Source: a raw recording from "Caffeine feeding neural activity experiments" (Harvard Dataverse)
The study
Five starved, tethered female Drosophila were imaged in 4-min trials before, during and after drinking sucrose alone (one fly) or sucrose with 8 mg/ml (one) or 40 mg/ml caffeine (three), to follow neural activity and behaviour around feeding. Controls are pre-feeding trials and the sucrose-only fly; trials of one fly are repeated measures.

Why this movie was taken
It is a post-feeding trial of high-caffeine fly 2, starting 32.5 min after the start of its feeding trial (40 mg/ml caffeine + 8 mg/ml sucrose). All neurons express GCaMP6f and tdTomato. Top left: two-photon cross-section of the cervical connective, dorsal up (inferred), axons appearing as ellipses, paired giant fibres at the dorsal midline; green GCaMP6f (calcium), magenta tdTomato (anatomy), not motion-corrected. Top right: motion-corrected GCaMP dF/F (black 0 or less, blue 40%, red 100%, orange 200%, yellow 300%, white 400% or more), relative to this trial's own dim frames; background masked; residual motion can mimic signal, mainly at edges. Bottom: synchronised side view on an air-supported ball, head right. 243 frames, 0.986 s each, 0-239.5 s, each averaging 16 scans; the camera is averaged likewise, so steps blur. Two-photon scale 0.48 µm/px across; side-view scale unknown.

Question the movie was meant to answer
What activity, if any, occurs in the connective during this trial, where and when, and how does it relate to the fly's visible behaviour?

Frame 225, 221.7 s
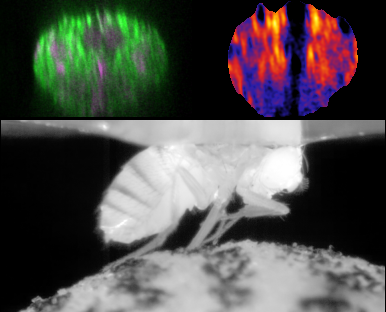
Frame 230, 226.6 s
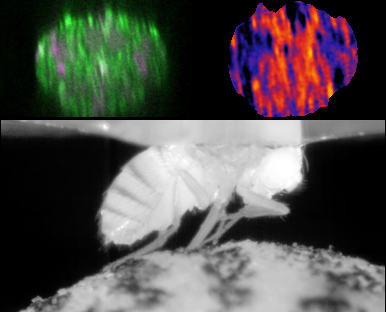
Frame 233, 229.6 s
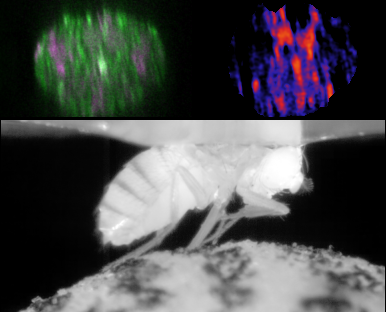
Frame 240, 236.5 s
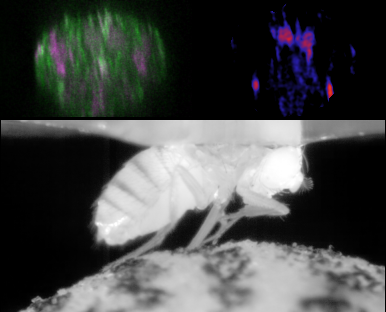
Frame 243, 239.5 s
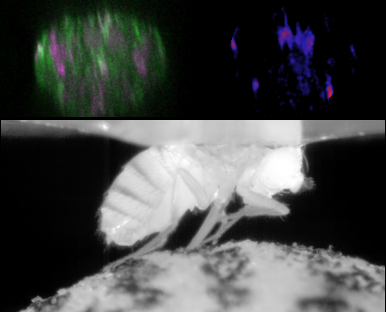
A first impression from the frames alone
Antenna folds and releases on the same timescale as the wave while the legs stay still. Seen: the arista, visible in front of the face through most of the trial, is hidden at 225.6 s when the wave is widest and is visible again by 229.6 s. The notes record a slow draw-in from 216.7 s. Legs, ball and head barely change. Established: antennal muscles are driven from the brain, so they do not need the neck connective. Inference: the wave may be the neck-level trace of an event that also engages brain motor circuits, pointing to a brain-wide or common driver rather than a purely nerve-cord source. It is a single coincidence.

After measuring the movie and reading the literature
Antenna folds once during caffeine-related nerve wave
In one caffeine-fed fly, the visible antenna folded fully out of view for a few seconds at the peak of the only large wave of neck-nerve activity in the trial and reopened as most of the wave faded, but this is a single event and its cause is untested.

What could not be tested comes first. There is one wave and one full antennal fold, in one fly. None of the five other movies contains a wave, so the pairing was not repeated, and no brain recording exists to test cause or direction.

What is seen is clear. The visible antenna drew in partly at 216.7-217.7 s, as connective activity began its main climb, and folded fully by 224.7-225.6 s, when the wave filled the connective. Visibility fell to 0.09 of median for a minimum shared with the connective peak. It returned at 228.0 s, close to the ventral fall at 227.6 s, while the giant-fibre region stayed bright until about 237 s. Head, bristle, mouth region and foreleg moved 0.06 px or less. The abdomen and hindleg did shift, so the fly was not wholly still.

Could processing have produced it? Each camera frame averages about one second, so a fast antenna could blur, but no light appears beyond its normal reach and the fold lasts several frames. The averaging does hide the order of events within a second. The wave depends on a dF/F baseline from the same trial, but raw green-to-red ratio also peaks at frames 228-229, and the anatomical pattern stays the same (correlation 0.975 or more). The section mixes ascending and descending axons, so it cannot show a source.

What speaks against a special link: three of four large dorsomedial rises had no fold; only the one that spread ventrally did. Shallow antennal draw-ins occurred 20 times in four other movies without a wave. In two of these movies they coincided with small connective rises, in two they did not. Ordinary antenna-activity coupling, partly mixed with tissue motion, is therefore a live rival. Before the wave, the same fly showed no positive relation.

Antennal muscles sit in the first antennal segment and their motor neurons in the brain (established). The fold thus suggests that brain motor circuits were active during this wave; that is inference, about 0.7. The first reader's step away from a nerve-cord source does not follow, since ascending axons could recruit the brain.

The source paper, PMC9411199, already reports these waves, their dorsal-to-ventral order, late giant fibres, and a rigid pose with micromovements. What is left as new is the identity and timing of one micromovement in one event, and it may be visible in Supplementary Movie 13, which could not be opened. Scoring antennae in the raw video for every wave of the three high-caffeine flies would settle it.

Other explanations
(1) Chance overlap with ordinary antennal movement, about 0.15. For: 20 shallow draw-ins without a wave. Against: none as deep or long; only 1 of 242 circular shifts matches the alignment, weak because it is one event in an autocorrelated trace. (2) Ordinary antenna-activity coupling, merely larger here because activity is larger; not excluded. For: two movies show small connective rises at dips. Against: no positive relation earlier in this trial, and negative relations in two movies (low-caffeine fly r -0.62, fly 3 before feeding r -0.56, a check, though moving forelegs may enter the antenna box there). (3) Head rotation or contact, below 0.03; excluded by checks. (4) Passive displacement by haemolymph pressure, about 0.07. For: abdomen smallest at f226. Against: near-equal contractions at about 150 and 205 s had only mild arista dips (to 134 and 148 pixels, a check and 14 traces) versus 36. (5) Direct caffeine action on muscle, about 0.05. Against: reversible and timed to the neural event. (6) Antennal deflection drives the wave. Against: dorsal activity was high before the fold; the deflection-encoding descending neurons in PMC9605690 are one ventral pair. They could add a small ventral part. (7) Nerve-cord, brain or common source for the wave: not separable with mixed axons at 1 frame/s.

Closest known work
Nearest: PMC9411199 (opened, passages): same dataset, same kind of wave, and rigid pose with micromovements. New here is only the naming and timing of one micromovement, the antennal fold, in one event. PMC10312633 (opened, passages): antennal, proboscis and abdominal movements tracked in tethered flies in a sleep/brain-potential study; rhythmic antennal movement in sleep and wake; no caffeine, connective wave or held fold. PMC9605690 (opened, passages): a descending pair encoding antennal deflection by the legs; sensory. PMC12669834 (opened, passages): muscles of the first antennal segment move the active joint. PMC3236231 (opened, passages): ouabain comas and loss of brain potassium balance; no antennal match among passages returned. PMC4749298 (not opened): seizure-related calcium imaging in Drosophila.

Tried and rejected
Registration of head, bristle, mouth, foreleg and thorax found nothing that would hide the arista. Duplicate frames: none. Motion blur in the averaged camera: no extra light appears beyond the normal arista reach (1.11 versus 0.90 grey levels), but total light in a wide region was not sensitive (18,234-18,536 versus an other-frame minimum of 19,162). Loss of focus or plane in two-photon: the tdTomato pattern correlation stays 0.975-0.987 through the wave, similar to 0.976-0.992 elsewhere, with shifts of about 1.6 px or less. Whole-trial antenna-activity correlation: 0.40 in this trial (driven by the event), -0.04, -0.62, -0.56, 0.10, -0.05 in the others. My first report omitted that dips in two movies coincide with small activity rises; fly 1's largest also came with a tissue shift of about 3 px. Searches for caffeine, seizure and antennal folding found no matching report.

